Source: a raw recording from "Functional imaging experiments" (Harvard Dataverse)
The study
The authors image one mushroom body output neuron type per fly (MBON03, MBON04 or MBON22) in 27 tethered Drosophila, each in five 5-minute trials: alone, before, during, and 1 h and 2 h after a second fly is introduced. Flies are apparently single- or group-housed.

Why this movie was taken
It is one recording of many, and the first, control trial of this fly: alone, 10 min after mounting. The fly is an adult female, head-fixed on an air-supported ball, single-housed (inferred from the label "iso"). Neurites of MBON04 (MBON-beta'2mp-bilateral) express GCaMP6s and tdTomato. Single-plane two-photon imaging; three panels of one field. Top, green: GCaMP6s (calcium). Middle: GCaMP6s dF/F, black (0 or less) through purple and orange to pale yellow (3.5 or more); F0 is each pixel's 20th percentile. Bottom, magenta: tdTomato, calcium-insensitive marker. 300 frames, 1.00 s apart, 0 to 300.6 s from scan start, each the mean of 8 raw frames; 0.311 µm/pixel; orientation unknown. Aligned on tdTomato and smoothed, with edges filled by reflection; focal drift, deformation and bleaching are uncorrected. No timed stimulus; walking is not shown. The authors excluded the first minute, when laser scanning onset appeared to affect fluorescence.

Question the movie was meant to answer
Does calcium in MBON04 neurites change over five minutes while the fly is alone, when and where, and is any change absent from tdTomato?

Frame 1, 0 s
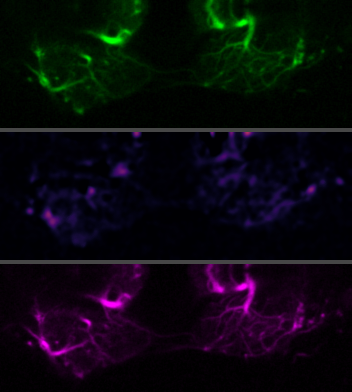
MBON04 is a mushroom body output neuron. Other work shows that it is glutamatergic: sparse dendrites in the β'2 zone of the medial lobe collect input from Kenyon cells, and dense axons carry the result to neuropils on both sides of the brain (PMC4273437). Dopamine neurons innervating the same zone can reweight the Kenyon cell synapses, and activating MBON04 with related glutamatergic output neurons promotes avoidance (PMC4273436). Spikes and synaptic input should raise calcium in its neurites, brightening GCaMP6s but not tdTomato. This solitary trial probes ongoing activity before any social partner arrives.

At the start, calcium is probably already modestly above its low level: dF/F averages about 0.2 across the fine arbors of both hemispheres, although it is barely detectable in the midline fibres. Thick trunks branch into these arbors and thin processes cross the midline. GCaMP6s largely matches tdTomato, so the brightest trunks probably reflect neurite volume and expression more than activity. A few spots are higher, in a thick medial neurite and at the lateral edges of both arbors. They could be local calcium, but small shifts in focus or alignment could also produce them, and scan onset may affect this first minute. Much of the bilateral arbor is probably axonal, though this plane alone cannot show it.

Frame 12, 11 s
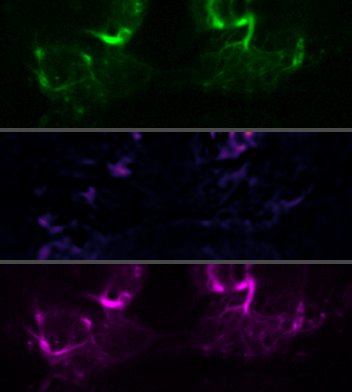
MBON04's fine arbors brighten in both hemispheres within about a second and then dim steadily for nine. GCaMP6s relative to tdTomato climbs about 8% by 1-2 s, most strongly in the lateral neurite of one hemisphere and faintly in the midline fibres. By 10 s it has fallen to 12-19% below that peak, while tdTomato brightness stays within about 1%, so focus cannot explain it. The bilateral timing fits shared drive to the MBON04 pair or activity carried across the midline, and firing may have tapered off rather than stopped at once. However, this fly's other four trials also open with high GCaMP6s that decays, over about 5 to 15 s. The transient is therefore probably a response to scan onset, perhaps to the light itself, or an optical effect on GCaMP6s, rather than spontaneous activity.

The change at 11 s is different: the brain has probably moved. Fine branches and midline fibres fade in both GCaMP6s and tdTomato, and a process appears below one arbor in both. The new dF/F patches there mostly report tissue entering the plane, not calcium entering the neurites. A body movement by the fly could cause this, but walking is not shown.

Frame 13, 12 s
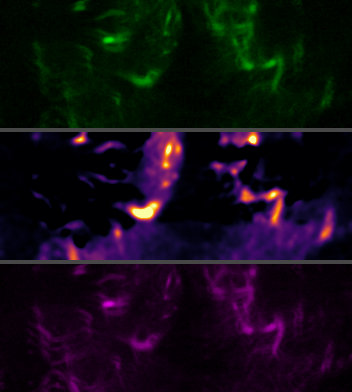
The brain almost certainly makes a larger, faster movement here, and the strong dF/F does not show MBON04 firing. The thick trunks of both hemispheres appear displaced by about the same distance in the same direction, and tdTomato shows the same displaced shapes as GCaMP6s. Fainter copies of the trunks remain near their old positions, so the tissue probably occupied at least two positions within this one averaged second, although a failed alignment could add to the jump. Trunks now lie over pixels with a low F0 and score very high, while the places they left fall to zero.

Both markers also dim, and the fine arbors and midline fibres are nearly lost, as blurring or a focus change would cause. This supports the movement inferred at 11 s. In a head-fixed fly, a struggle, a proboscis extension or an abdominal contraction could shift the brain this way. MBON04 may also have changed its activity during such a movement, but this frame cannot show it.

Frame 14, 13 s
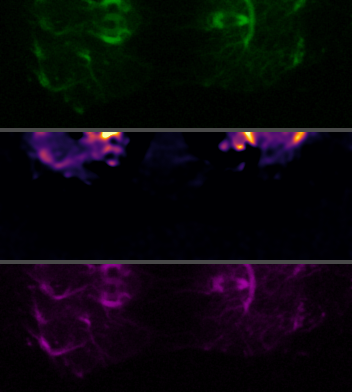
The brain appears to keep moving, but now in the opposite direction. MBON04 neurites that were displaced one way at 12 s have left those positions, and copies of the lateral branches and medial trunk now appear beyond the other side of the trunks' earlier place. tdTomato repeats the same doubled pattern, including two similarly angled lateral neurites in one hemisphere, so the tissue probably occupied different positions within this averaged second. A recoil after a struggle would fit, though alignment errors could create or enlarge the reversal.

The high dF/F therefore mostly reports neurites covering normally dim pixels, not calcium entry. Nor does its fall to zero across most of both arbors show inhibition: displaced or averaged tissue would lower GCaMP6s there too. Fine branches partly reappear in both markers, most clearly in one hemisphere, suggesting that their focus is recovering. Any calcium change during this movement remains unresolved.

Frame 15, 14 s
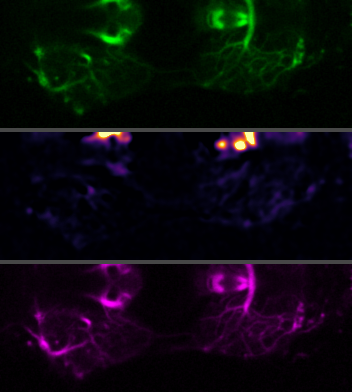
The brain has probably stopped moving fast enough to blur the image, and MBON04's neurites carry slightly more calcium than just before the movement. In both hemispheres the trunks, fine arbors and midline fibres are sharp again in GCaMP6s and tdTomato, so they were not damaged, only out of register or focus. dF/F is low, but GCaMP6s relative to tdTomato is about 5-9% above its 10 s level in both arbors. Because GCaMP6s usually takes a second or more to decay, this could be the remainder of a rise during the movement itself, or the start of one; a small focus change could also contribute.

The strong dF/F beside the medial trunks is not activity: both markers show mirror-image copies of the trunks there, as expected from reflection filling. The filled strip is about 7 µm deep, so the brain probably still lies that far from its usual position, with alignment compensating. The strip lies on the side expected if the tissue is now displaced opposite to its 12 s jump, which supports the recoil inferred at 13 s, although alignment errors could exaggerate its size.

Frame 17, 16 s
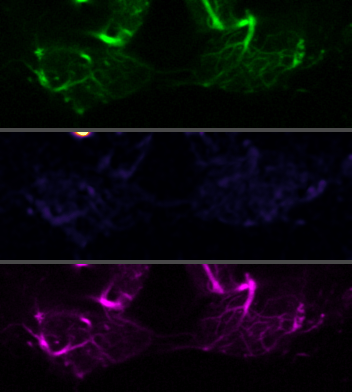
The brain probably settles back toward its earlier position over about two seconds, more slowly than it was thrown out of place. The mirrored trunk copies shrink at 15 s and are gone from beside the medial trunks by 16 s, where real MBON04 neurites, including a thick oblique process and the trunk's side branch, return to view in both markers. This supports the remaining displacement inferred at 14 s and fits tissue relaxing after a body movement. The strong dF/F there disappears with the copies, so its loss is not calcium clearance. The one intense spot left, at the field's edge, is also bright in tdTomato and probably marks tissue in an unusual position.

MBON04 calcium probably rises modestly in both hemispheres after the movement. By 16 s GCaMP6s is 12-13% brighter across both arbors than at 8-10 s, while tdTomato differs by no more than 1%, and a faint dF/F spreads evenly through the arbors and midline fibres. Recovering focus would have brightened both markers. The movement, or the drive behind it, may have excited the MBON04 pair, but one occurrence cannot show a link.

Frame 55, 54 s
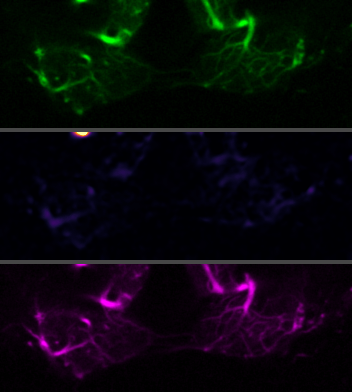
MBON04 calcium relaxes and then rises again in both hemispheres, while the brain makes further small movements. The rise seen at 16 s is gone by about 20 s, a brief smaller one follows near 23 s, and both arbors are low from about 36 to 45 s. The patches beside the thick medial neurites and at the lateral edges, strongest near 22 s and faded by 41 s, are different: tdTomato changes with them around the medial neurites, so they mainly report tissue position.

At 46 s the brain jerks briefly. Fine branches and the path to the midline change in both markers, and strong dF/F patches appear beside the medial neurites for one second. The tissue returns by 48 s, but both arbors and the bent lateral neurite stay brighter. By 52 s GCaMP6s relative to tdTomato is 11-13% above its level before the jerk, then it falls again by 55 s. As after the movement at 12 s, calcium rises with or just after a shift, so body movement, or the drive behind it, may recruit the MBON04 pair. The intense edge spot persists in both markers, suggesting a lasting difference in tissue position rather than sustained firing.

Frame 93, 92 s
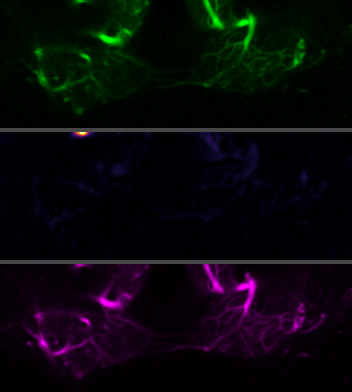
MBON04 falls to its lowest calcium so far and then switches abruptly to a higher level in both hemispheres. From 56 to 64 s both fine arbors are dark, although midline fibres and a long upper neurite enter the plane and brighten in tdTomato too. Between 65 and 67 s GCaMP6s brightens by about 20% across both arbors, while tdTomato changes by only about 1%. The midline fibres and the lateral neurites of both hemispheres join in. The signal stays raised for roughly 8 s, and the commissural fibres drift out of the plane before it falls, so a depth shift cannot explain it.

Smaller rises shared by both arbors follow near 80, 84 and 90 s, each lasting a few seconds. Their common timing fits shared drive to the MBON04 pair, perhaps from Kenyon cells, or firing in axons that reach both sides. The patches beside the medial neurites still come and go with their shapes in tdTomato, so those mostly report movement. Because these rises continue beyond the first minute, scan onset cannot explain them.

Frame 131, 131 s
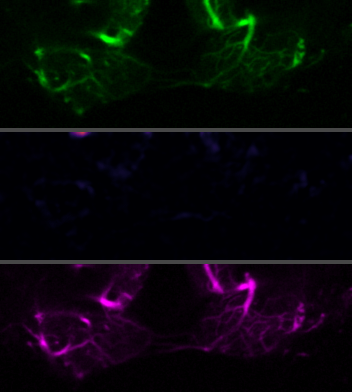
MBON04 calcium rises in both hemispheres by 99 s. GCaMP6s relative to tdTomato climbs about 14-15% above its level at 94-95 s in both arbors, and the bent lateral neurite that brightened most at 2 s brightens again, while its tdTomato stays nearly constant. Input shared by the MBON04 pair, perhaps from Kenyon cells, could produce this. The midline fibres scarcely join in.

The level holds for about five seconds and then fluctuates with smaller shared peaks, including one near 110 s, until the early 120s. The bent neurite stays raised in GCaMP6s alone, so repeated firing explains it better than a held tissue position. The spots beside the medial neurites change with tdTomato and still mainly report depth. From about 126 to 129 s the midline fibres and the long upper neurite brighten by a third or more in both markers, showing a slow shift in depth that brings a commissural path into the plane. By 131 s both arbors are low. The edge spot dims in both markers then, so tissue position also changed, but tdTomato barely falls across the arbors and the dimming there is probably lower calcium.

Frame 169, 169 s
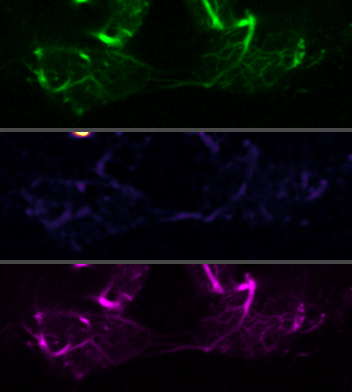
MBON04 repeatedly raises calcium in both hemispheres, while brain movements add a separate signal. From 137 to 142 s GCaMP6s relative to tdTomato is about 13-15% above its level at 131 s in both arbors, and then falls to a quiet stretch from 145 to 153 s. Shared Kenyon cell input or spontaneous firing could cause this.

The two components separate. Near 148-150 s the midline fibre and a long upper neurite in one arbor are raised while the fine branches stay dark; both neurites brighten as much in tdTomato, so a depth shift accounts for them. Around 154 s the tissue shifts again, and both arbors brighten within a second or two and keep climbing. By 158 s GCaMP6s is 16-18% brighter, with tdTomato within 2%. The signal remains raised at 163 s, when the bent lateral neurite is bright but the midline fibre is dark, and at 169 s, when the fibre is clear again. A rise that lasts some 15 s through different depths points to continued or repeated firing. It began with a movement, as at 46 s, so a behavioural or arousal signal could be driving it.

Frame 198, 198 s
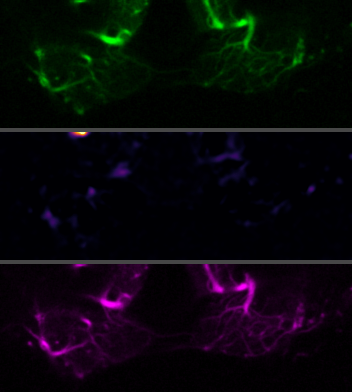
MBON04's calcium stays raised and pulses in both hemispheres before falling, while its brain swings between opposite depths. Both arbors remain high until about 174 s, dip, and rise again by 6-9% at 179 s and about 8% at 188 s relative to the dips just before. tdTomato does not brighten with the first of these and changes by no more than 4% at the second. Input shared by the pair could cause them, as proposed for 99 and 163 s. By 198 s both arbors have fallen to a low level.

Depth produces the other pattern. At 183 s the midline fibre, its path toward the trunk and the long upper neurite of the opposite arbor stand out, as at 150 and 169 s, and tdTomato shows them equally while much of the fine arbor is dimmer. By 198 s the tissue appears to lie at the other extreme: both markers lose the midline fibre and the trunk's continuation toward it, while other fine branches sharpen. dF/F is then confined to patches beside the medial neurites and at the lateral edges, so neither pattern shows firing passing between branches. Slow postural or pressure changes could drive the swing.

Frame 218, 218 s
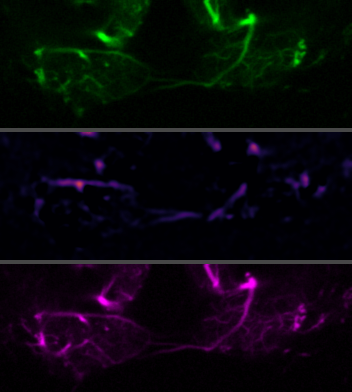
MBON04 calcium rises and then falls in both hemispheres, while a separate drift in depth brings a commissural neurite into the plane. From about 202 to 210 s GCaMP6s relative to tdTomato is 8-11% above its 197 s level in both arbors, with tdTomato within about 2%. Between 210 and 215 s it drops by 10-15%, again with almost no change in arbor tdTomato, and both arbors become quiet. The fall takes a few seconds, as expected if firing largely stops and GCaMP6s then decays.

The commissural change is positional. By 212 s the midline fibre and the long upper neurite of the opposite arbor have brightened together, by half or less, and to the same extent in tdTomato. By 218 s the medial trunk continues unbroken to the midline, where fibres cross and one appears to join that upper neurite. The strongest dF/F therefore lies along neurites entering the plane just as calcium in the arbors is low. Their continuity suggests a crossing axon, although polarity remains unproven, and explains why these segments tend to brighten together. The edge spot fades in both markers by 216 s, confirming that its signal was positional.

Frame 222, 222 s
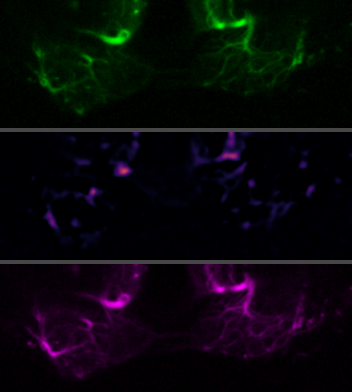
The fly's brain probably shifts abruptly in depth, reversing within about two seconds a drift that took several, while MBON04 shows no clear calcium response. Through 220 s the commissural path stays in the plane and its dF/F only flickers. At 221 s the trunk's path to the midline fades as fine branches emerge, and by 222 s that path and the long upper neurite are largely lost from both GCaMP6s and tdTomato. A looped medial neurite and a dense branching arbor replace them in both markers, resembling the opposite extreme at 198 s, so their dF/F patches mainly report tissue entering the plane. The speed suggests a brief body movement, but the neurites stay sharp, unlike at 12 s.

Both arbors have been quiet since about 213 s and remain so at 221 s, when the tissue was probably midway. Intermediate depth therefore does not itself raise dF/F, which supports reading the shared rises at 179, 188 and 202-210 s as calcium. Not every movement brings a rise: unlike at 46 and 154 s, GCaMP6s relative to tdTomato does not change clearly here.

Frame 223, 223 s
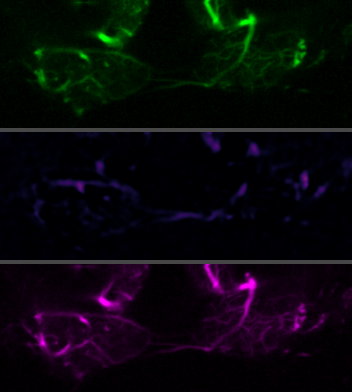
The fly's brain probably springs back within about one second, returning the commissural neurite to the plane, with no clear MBON04 calcium response. At 223 s the trunk again runs unbroken to the midline, where fibres cross toward the long upper neurite of the opposite arbor. tdTomato regains the same path, so the modest dF/F along it mainly reports tissue re-entering the plane. The looped medial neurite disappears from both markers, and its strong dF/F vanishes with it, as expected from a change of depth rather than calcium clearance.

This corrects my 222 s reading: the shift was a brief excursion, not a lasting reversal of the slow drift. A short body movement followed by elastic recoil would fit, and recovery is faster than after 12 s. The fine arbors now show little dF/F. Because GCaMP6s decays slowly, a large, widespread calcium rise during the excursion should probably have left a trace, though a small one could be missed.

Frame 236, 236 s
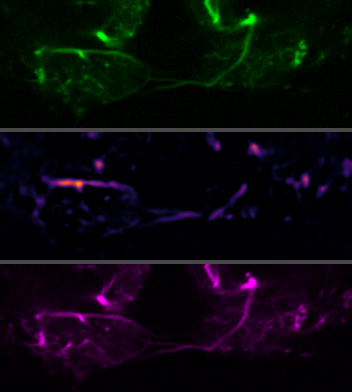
The fly's brain probably flicks briefly in depth again, then drifts further than before, bringing more of MBON04's commissural neurite into focus. At 229 s dF/F drops almost to zero in both hemispheres, while the midline fibres fade in tdTomato too and other fine branches sharpen, so this is not inhibition. The path is back by 230 s. By 236 s the long upper neurite has its strongest dF/F yet, the midline fibres and opposite trunk rise less, and most fine arbor stays dark.

This rise needs no calcium. Along the upper neurite tdTomato reaches about 2.3 times its usual brightness and GCaMP6s rises by the same factor, while the bent lateral neurite breaks up further. The brightest dF/F in one neurite can therefore come wholly from depth.

MBON04 itself is quiet. Relative to tdTomato, GCaMP6s in both arbors has stayed low and nearly flat since about 213 s, through slow drift, two brief excursions and different depths. A steady ratio across such movement also shows that depth alone does not create the bilateral rises seen earlier.

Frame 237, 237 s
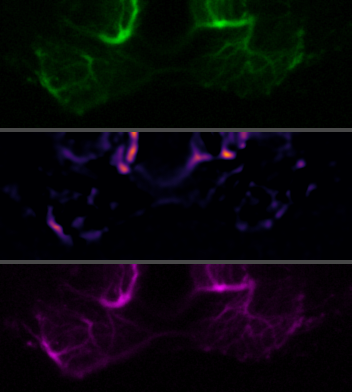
The fly's brain probably jerks in depth again within about one second, taking MBON04's commissural path out of the plane. The long upper neurite and the crossing fibres that join the opposite trunk vanish from both GCaMP6s and tdTomato. In their place come thick looped and transverse medial neurites, the branching arbor of one hemisphere and a different, arched midline strand. This resembles the excursion at 222 s but reaches further, so another brief body movement is likely, and the neurites stay fairly sharp, as if the tissue held its new depth for most of this second.

The strongest dF/F lies along those medial neurites and one arbor's lateral edge, all prominent in tdTomato, so it mainly reports tissue entering the plane. A faint dF/F arc between the medial trunks may be another, out-of-focus crossing bundle. The upper neurite's loss is not calcium clearance, since tdTomato falls as much. Most fine arbor shows little dF/F, but both markers have dimmed there and one arbor's GCaMP6s has fallen slightly less than its tdTomato. Different tissue is in view, so a calcium rise beginning during the jerk cannot be excluded.

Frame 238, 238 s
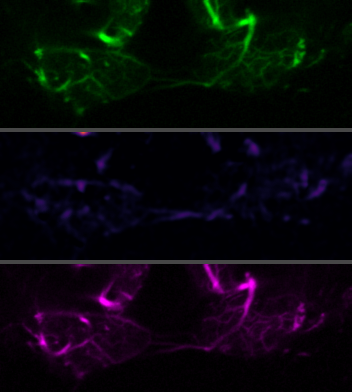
The fly's brain springs back within about one second, and MBON04 calcium is now clearly raised in both hemispheres. One trunk again runs to the midline, where its fibres fork toward the opposite arbor, and tdTomato regains the same path. But GCaMP6s across both arbors is 12% brighter than during the quiet stretch from 213 to 236 s, while tdTomato is 2-3% dimmer, and the midline fibres also gain more GCaMP6s than tdTomato. Returning tissue cannot explain this. The rise appeared within the two seconds of the jerk, so a body movement, or the drive behind it, probably recruited the MBON04 pair, as may have happened at 46 and 154 s. The excursions at 222 and 229 s brought no such rise, so brain displacement alone is not enough.

The looped and transverse medial neurites leave both markers, taking their strong dF/F with them, so that loss is not calcium clearance. The return may not be to the 236 s depth: the bent lateral neurite looks more continuous and the edge spot reappears, both in tdTomato too. The long upper neurite's weaker dF/F is matched in tdTomato and reflects that position.

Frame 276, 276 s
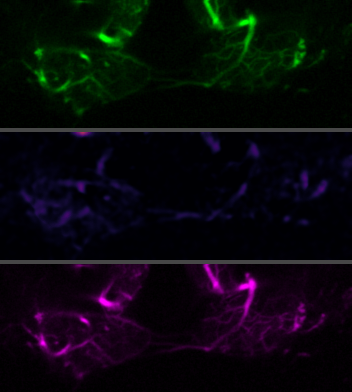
MBON04 decays from its 238 s rise within about three seconds and then produces the largest bilateral calcium rise since scan onset. Both arbors are low by 247 s. Between 249 and 252 s GCaMP6s brightens by 26% in one arbor and 18% in the other, while tdTomato changes by 4% or less, and the commissural path joins in. The ratio falls most of the way by about 255 s, as expected after a short burst read out by slow GCaMP6s. Input shared by the pair, or firing carried across the midline, could produce it. A modest tissue shift at 249-250 s accompanies its onset, again suggesting a link with the fly's own movement.

Smaller shared rises follow near 262 and 267 s. At 263 s the midline path weakens and dF/F moves to other medial and lateral patches, as in earlier depth shifts, and the path returns by 270 s. At 276 s GCaMP6s relative to tdTomato rises again by 13% in one arbor and 10% in the other, with the edge spot. dF/F makes it look one-sided, but both hemispheres take part, so shared drive remains likely. A tilt or deformation may add to the stronger side.

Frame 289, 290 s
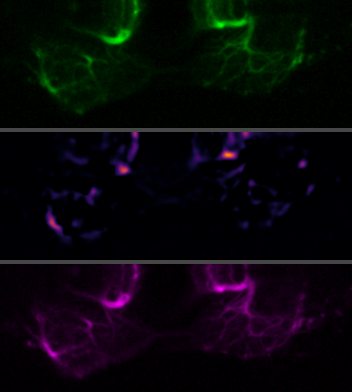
The fly's brain probably slides through its depth range again, ending in a larger shift like those at 222 and 237 s, with no clear MBON04 calcium burst. GCaMP6s in both arbors declines after 276 s and is low by about 283 s; the commissural path and long upper neurite return at 284 s in both markers and fade again. By 288 s dF/F is again low, apart from faint medial patches, and at 290 s it is strong along the medial neurites and one arbor's lateral edge. tdTomato shows the same looped and transverse medial neurites, while the trunk's path to the midline is lost and a fainter arched strand crosses instead. The strong dF/F therefore mainly reports tissue entering the plane. The larger final step suggests a body movement added to slow drift.

At 284 s the commissural path resembles 276 s, but GCaMP6s relative to tdTomato is lower in both fine arbors. This favours calcium at 276 s, although the edge spot is also gone, so the positions probably differed.

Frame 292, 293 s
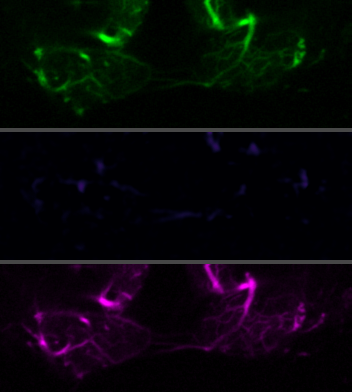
The fly's brain probably slides back in depth over about two seconds, restoring MBON04's commissural path with no clear calcium response. The return is graded: at 291 s the transverse medial neurite starts to break apart in tdTomato and its dF/F weakens, and by 292 s the trunk again reaches the midline, where its fibres fork toward the opposite arbor. At 293 s the tissue has moved only slightly further. The strong medial and lateral dF/F fades as those neurites leave or change shape in both markers, so its loss mainly reports movement, not calcium clearance.

This recovery is slower than the one-second recoils at 223 and 238 s, so a held posture may have relaxed gradually rather than sprung back. Both fine arbors stay near rest at 292 and 293 s, arguing against a large, widespread burst during the shift. The faint dF/F along the commissural path has a tdTomato counterpart, and returning tissue is enough to explain it.

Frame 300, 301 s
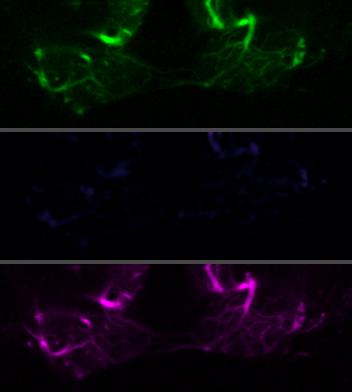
MBON04 ends the solitary trial near its low calcium level after one more small bilateral rise, while its brain probably drifts away from the commissural depth. dF/F along the midline fibres fades by 296 s as the trunk's path to them weakens in tdTomato too, so this is not falling activity. At 298 s GCaMP6s brightens by 6-9% through both arbors and the bent lateral neurite while tdTomato is about 3% dimmer, so input shared by the pair probably caused it, although the depth was not quite the same. By 300 s much of the dF/F gathers at the medial trunks and nearby branches, some of which also sharpen in tdTomato, so focus explains that part.

Over five minutes alone, MBON04 shows repeated bilateral rises of about 10-20% over tdTomato, lasting from a few seconds to about 20 s and separated by quiet stretches. They occur at many depths and several begin with a brain movement, so they probably reflect ongoing activity, perhaps tied to the fly's behaviour. There is no trend large enough to call a change of state. Low dF/F does not mean silence: steady firing would be absorbed into F0.

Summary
MBON04 neurons gather Kenyon cell input in the β'2 zone and, in other work, send glutamatergic axons to both hemispheres (PMC4273437) and, with related neurons, favour avoidance (PMC4273436). GCaMP6s reports calcium from their spikes and synaptic input, while tdTomato tracks the neurites themselves. Both arbors brighten at 1-2 s and dim by 10 s, probably an effect of scan onset. From 11 to 16 s the brain moves abruptly, recoils and resettles, and calcium rises modestly. Afterwards both arbors repeatedly gain about 10-20% in GCaMP6s over tdTomato, near 52, 67-75, 99, 137-142, 154-175, 238, 252 and 276 s, with smaller rises between. They are quiet near 36-45, 56-64, 145-153 and 213-236 s. Separately, the brain drifts in depth, bringing commissural fibres into the plane around 127, 148, 218 and 236 s, and brief excursions at 46, 222, 237 and 290 s replace them with looped and transverse medial neurites. By 301 s calcium is low again, although steady firing would be hidden in F0.

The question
Yes: calcium changes, modestly and reversibly. Outside the first 16 s, GCaMP6s relative to tdTomato rises and falls together in the two arbors (correlation about 0.9), while tdTomato brightness there varies less than half as much around its slow bleaching. Differences in the tdTomato image explain at most about a quarter of the changes, and the two arbors still vary together once that is removed. The clearest rises are at 65-67 s (about 20%), 154-158 s (18-19%), 236-238 s (about 15%) and 249-252 s (about 20%). The midline fibres and one medial trunk follow; the other trunk barely does, although its display is partly saturated. The strongest dF/F, at 12-13, 222, 236, 237 and 290 s, and the edge spot are not calcium, because tdTomato changes equally. One plane cannot exclude small depth effects. tdTomato bleaches by roughly a fifth, so a slow trend in the ratio cannot be read as calcium, and GCaMP6s troughs show no large net change.

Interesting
1. MBON04 calcium tends to rise with movement. After the largest brain movements beyond 20 s, the arbor ratio rises on average about 4% within three seconds, more than at shifted times, with clear rises at 154, 237 and 249 s but none at 222 or 290 s. The association also appears in two of this fly's four other trials. Walking raises activity across much of the fly brain (PMC10168698), so MBON04 may carry a behavioural or arousal signal. I am fairly sure of the association here, not of its cause. Synchronised body video with fast volumetric imaging would test it.

2. Both arbors fluctuate almost as one. This could reflect shared Kenyon cell or dopamine drive to the pair, or axons of each cell filling both sides. I am confident of the synchrony, not its origin. Labelling or silencing one MBON04, or silencing Kenyon cells, would separate these.

3. MBON04 neurites appear to cross by more than one route: midline fibres joining trunk to opposite arbor (218 s), and a fainter arch between the medial neurites (237 s). Separate bundles might carry output to different targets. I am moderately sure of two routes, but not their polarity. Single-cell labelling, presynaptic markers or connectome tracing would show it.

